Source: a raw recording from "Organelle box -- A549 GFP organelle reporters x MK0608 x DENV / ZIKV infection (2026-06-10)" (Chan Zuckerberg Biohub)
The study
Live A549 human lung adenocarcinoma cells carry one GFP organelle marker and one mCherry virus reporter. Wells are uninfected or infected with the virus matching the reporter, with the replication inhibitor MK-0608 or its solvent DMSO.

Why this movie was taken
It is one of 16 fields from well C5 (Zika virus plus DMSO), part of a systematic collection; it was not chosen for what it shows, and fields may overlap. Top left: GFP-TOMM20, mitochondrial outer membrane. Top right: label-free phase, one plane. Bottom left: mCherry pAL17, a ZIKV translocation sensor; from general knowledge, not the record, such sensors are anchored in the endoplasmic reticulum and are built to enter the nucleus if the viral protease cuts them. Bottom right: merge, GFP green, mCherry magenta. Spinning-disk confocal, 0.352 µm per pixel. Four frames, 0, 6, 12 and 18 h after the first; filming began a few hours after virus was added, dose not given. GFP is a maximum projection that may miss part of the cell depth. Contrast is fixed, gamma 0.7, and bright parts can saturate; bleaching, drift and focus are uncorrected. Cells can move, divide or detach unseen between frames.

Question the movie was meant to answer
Do mitochondrial organisation, sensor location and cell appearance change over 18 h in Zika-exposed cells without the drug, and if so how and in which cells?

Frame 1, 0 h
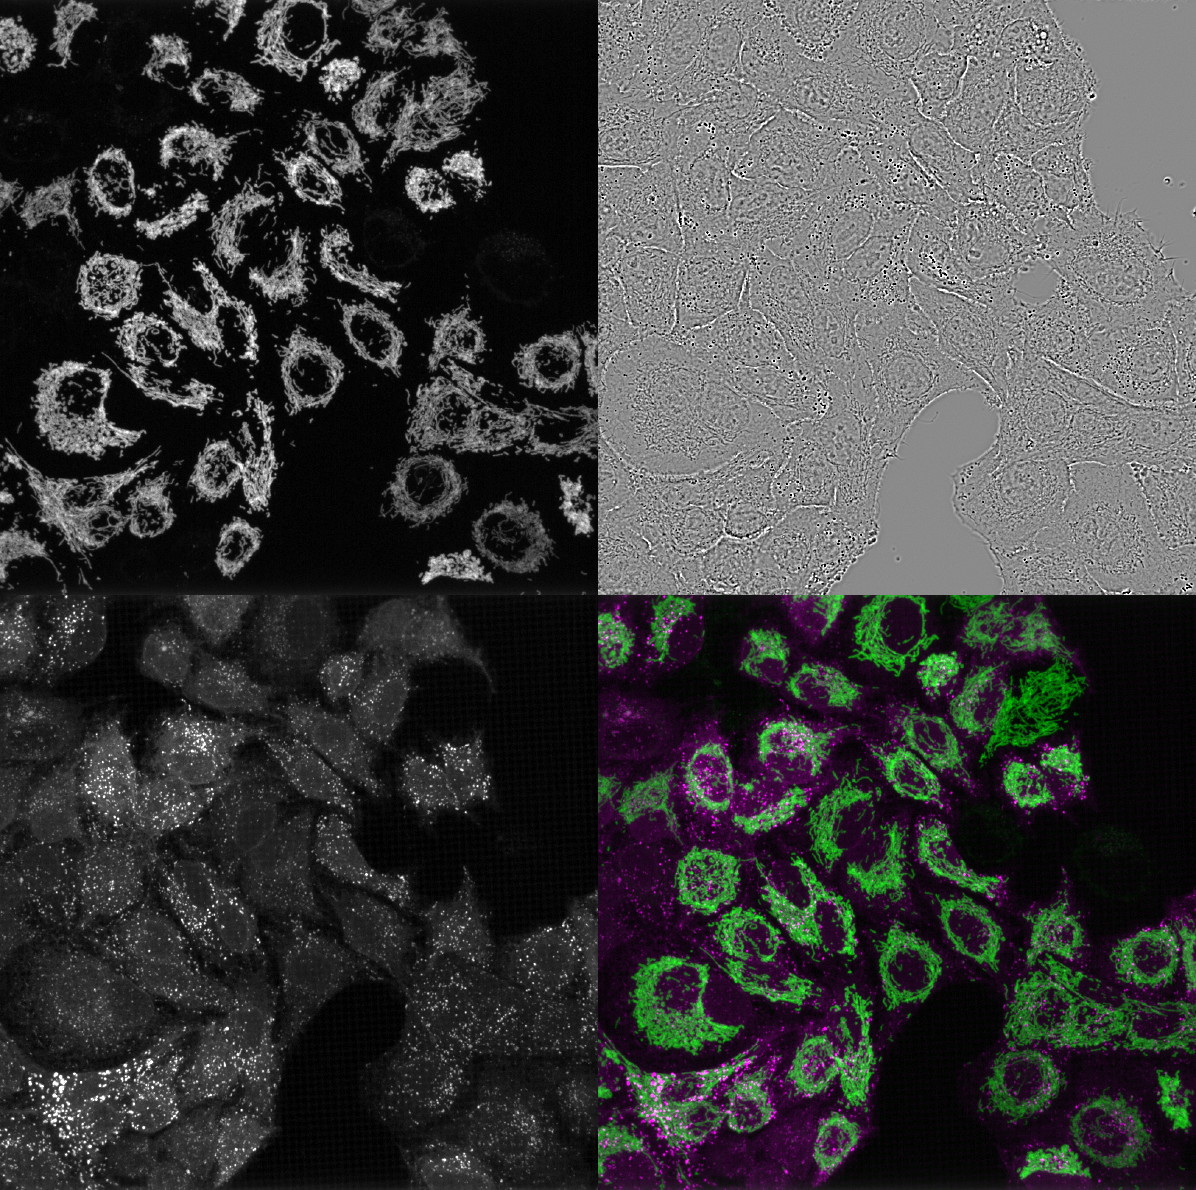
These A549 lung epithelial cells are building blocks for a virus that copies its RNA on remodelled endoplasmic reticulum (ER). Zika genomes are translated there into one polyprotein, which the viral NS2B-NS3 protease helps cut. The pAL17 sensor is presumably held on the ER until that protease frees its mCherry to enter the nucleus, so nuclear signal would report viral protein production. TOMM20 marks mitochondria, which fuse, divide and travel along microtubules while contacting the ER; in other work flaviviruses alter their shape. Without MK-0608, replication can proceed.

A few hours after virus addition, the cells look largely healthy. They form a spread, nearly continuous sheet with free edges around cell-free gaps. Most have tubular mitochondria packed around the nucleus, though a few compact cells carry denser, shorter-looking ones, and in a very large cell they form a crescent on one side. A few cells express almost no TOMM20 reporter. The sensor is diffuse with bright puncta, strongest in certain cells; the puncta are perhaps aggregates or lysosomal mCherry. No nucleus clearly stands out above its cytoplasm, so protease activity is not evident yet, but this cannot show which cells are infected. This mixed starting population means later changes must be judged cell by cell.

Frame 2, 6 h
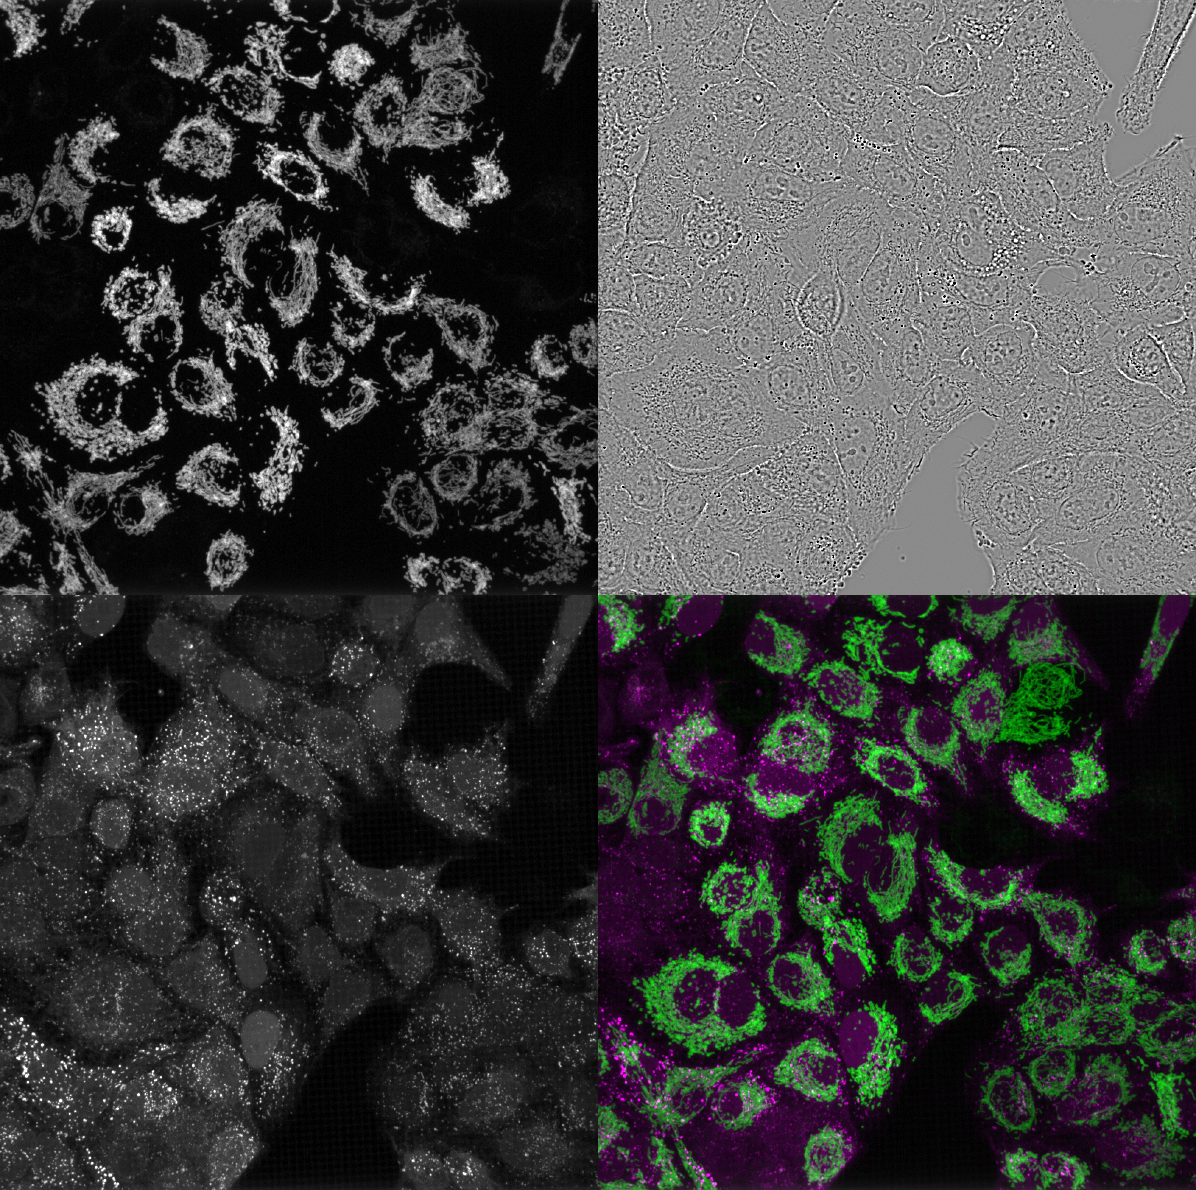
The viral protease has probably become active in a subset of cells, which would mean Zika RNA is being translated there. Several nuclei now hold more mCherry than their surrounding cytoplasm, most clearly in the cell beside the lower gap, where the nucleus is about twice as bright, and in a few others in the centre and upper part of the sheet. That fits cleaved pAL17 entering the nucleus. In a comparable A549 reporter, nuclear entry began 8 to 9.5 h after infection (PMC5850402). Uninfected wells show no such distinct nuclei at this time, so basal leakage is an unlikely cause. Most other nuclei remain ambiguous, so infection is either patchy or unsynchronised.

Mitochondria have shortened in some cells. The very large cell's network is now mostly short rods and dots, and the cell with the brightest nucleus carries thick, separate pieces pushed to one side. Fission outpacing fusion would explain this, but across the field the shift is slight and little larger than in uninfected wells, so it cannot yet be credited to virus. Long tubules persist in a central pair and among lower-right cells.

Phase-bright vesicles now crowd a binucleate, reporter-poor cell near the centre, which had only a few at 0 h, and some gather in a cell at the upper edge. A cell beside the long-tubule pair has rounded up, either to divide or in distress. Most of the sheet stays spread, and cells have moved into much of the upper-right gap.

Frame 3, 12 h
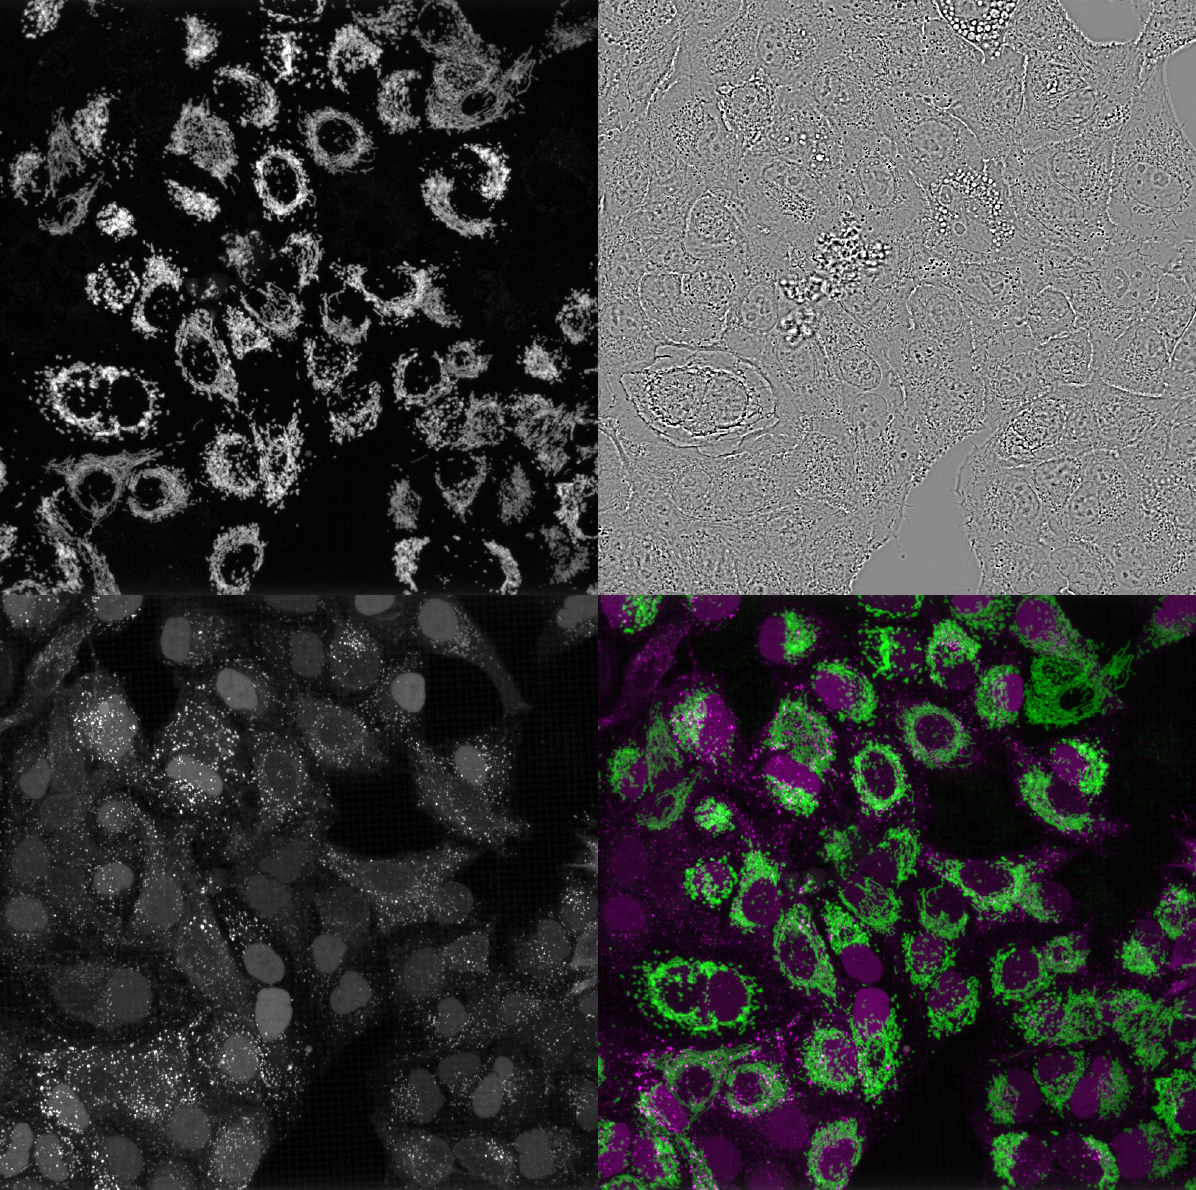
Viral protease activity has probably spread through much of the sheet. Nuclei that stand out sharply from their surroundings have risen from several to over thirty, from the upper cells to those beside the lower gap, as expected if Zika translation continues and cleaved pAL17 accumulates. Uninfected wells, and infected wells given MK-0608, show few or none at this time, so the change depends on replication rather than on sensor leakage. The staggered appearance fits unsynchronised infection. Some nuclei remain dim.

Mitochondria are shorter and more scattered in many cells, now beyond what uninfected wells show, but do not track the sensor closely. The very large cell has gathered thick mitochondrial pieces around its two nuclear compartments and retracted, though only one compartment has gained mCherry, and modestly. A lower-left cell without obvious nuclear mCherry keeps long tubules.

In the centre, a clump of blebs with faint TOMM20 remnants suggests at least one cell has died. Phase-bright vesicles now fill the cell at the upper edge and have multiplied in the reporter-poor cell near the centre. Zika can cause vacuolation (PMC6971992), but that cell's infection is untestable here, and occasional vesicle-filled cells also occur in uninfected and MK-0608 wells. Most neighbours stay spread, and the sheet has extended further into the upper-right gap.

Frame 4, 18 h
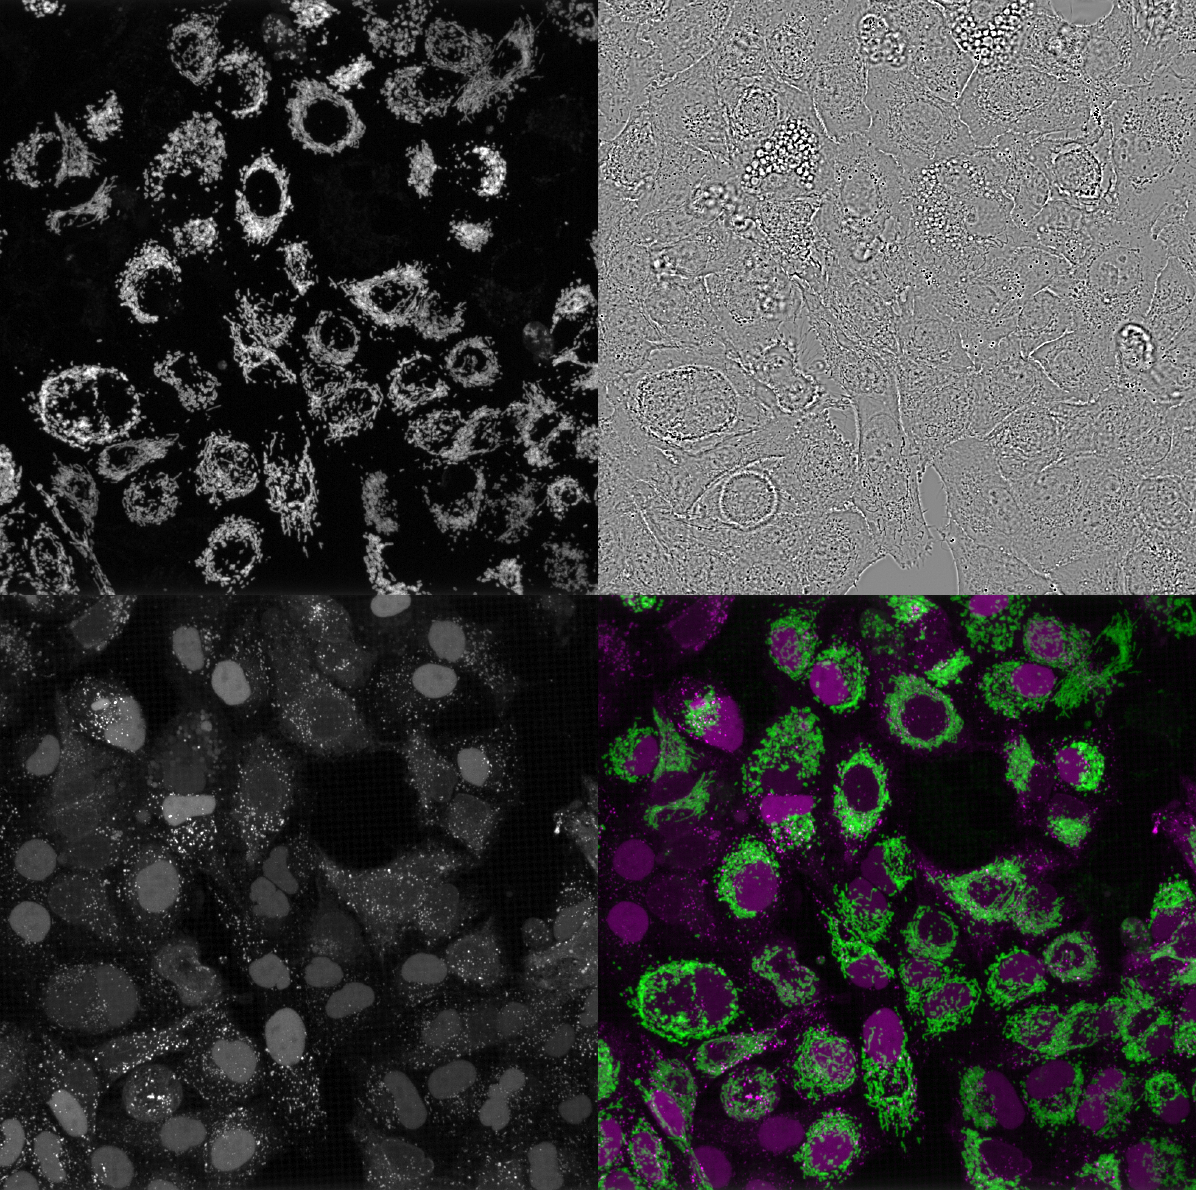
Cleaved sensor keeps accumulating, while damage appears in single cells rather than across the sheet. Few additional nuclei have become positive, but those already positive stand out far more, because many brighten further while the cytoplasm around them empties of diffuse mCherry and puncta. The two reporter-poor cells at the left edge show both changes. This fits an active protease consuming the ER-held pool, perhaps with less new sensor made. Uninfected wells keep their cytoplasmic signal, and MK-0608 wells show only their first bright nuclei now, so the drug delays rather than abolishes the switch. Two upper-central cells with perinuclear mitochondrial rings still lack nuclear mCherry, so response remains uneven.

Vacuolation has advanced most in an upper-left cell: a few vesicles have become a packed mass, some holding faint mCherry, and its tubular mitochondria are now separate granules. The bright, flattened nucleus against it lies across a cell border, probably in a neighbour. Swollen ER-derived vacuoles, reported in Zika infection (PMC6971992), are one explanation and swollen lysosomes another; MK-0608 wells also contain a packed cell. Elsewhere short rods predominate, but some long tubules survive.

The central bleb clump has dispersed, and new blebbed bodies, two with faint TOMM20, suggest further deaths or drifting remnants. A lower-left cell has rounded up with sensor puncta clustered at its centre, to divide or die. The very large cell stays attached but contracted, its organelles still held in a compact mound. Living cells still narrow the lower gap.

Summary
Zika virus translates its genome on the ER, where the viral protease helps cut the polyprotein. The pAL17 sensor presumably sits on the same membrane and releases mCherry to the nucleus when cut. At 0 h these A549 cells form a spread sheet with mostly tubular mitochondria, and no nucleus clearly exceeds its cytoplasm. By 6 h several nuclei do, suggesting the first protease activity, and some cells have shorter mitochondria. By 12 h over thirty nuclei are positive, mitochondria are more scattered, and a central clump of blebs suggests at least one death. By 18 h few nuclei are added, but the cytoplasm empties of sensor, so positive nuclei stand out more; an upper-left cell is packed with vacuoles, and more blebbed bodies appear. Throughout, most cells stay attached, and the sheet closes into its gaps, as uninfected sheets do. Unsynchronised infection would explain this staggered response, with damage still confined to scattered cells. In a similar A549 reporter line, over half of infected cells died within 16 h of nuclear entry (PMC5850402), so filming may stop before most deaths.

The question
Largely answered: all three features change, unevenly. Sensor redistribution is clearest: absent at 0 h, in several nuclei at 6 h, and in over thirty at 12 and 18 h, including reporter-poor cells at the left edge. Two uninfected fields show no such rise, and two MK-0608 fields show it only at 18 h and in fewer cells, so it depends largely on viral replication. Mitochondria become shorter and more separate from 12 h, modestly beyond uninfected fields, while some long tubules survive to 18 h. Fission outpacing fusion would explain this; other work reports fragmentation by Zika in neural cells but elongation in Huh7 cells (PMC7785723). Appearance changes in fewer cells: vesicles from 6 h, suspected death from 12 h. Vesicle-filled cells also occur in uninfected and MK-0608 wells, and blebbed bodies in MK-0608 wells, so neither is specific to replication. Each control condition is one well, and six-hour gaps hide the order of events within cells.

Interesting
First, a vacuolated, reporter-poor cell near the centre has a few vesicles at 0 h, is crowded with them by 6 h and remains attached at 18 h. Vacuolation is therefore tolerated for hours, and similar cells in uninfected and drug-treated wells suggest it need not come from Zika. I am confident of the persistence, but not the cause. Staining for viral envelope, ER and lysosomal markers would distinguish these.

Second, bright sensor puncta become sparser, halving among lower-left cells between 12 and 18 h, after many nuclei have brightened. Puncta also thin in one uninfected field, though less than here, so bleaching or turnover contributes. Stored sensor might be cut, degraded or no longer replaced. I am moderately sure that infection adds to the loss. Lysosomal co-labelling, photoconvertible sensor and protease-dead virus would test it.

Third, two upper-central cells keep perinuclear mitochondrial rings without nuclear mCherry at 18 h, despite cytoplasmic sensor. They may be uninfected, delayed or resisting infection. The contrast is clear; its meaning is a guess. Viral RNA and interferon-response staining after imaging, compared with uninfected wells, would test it.

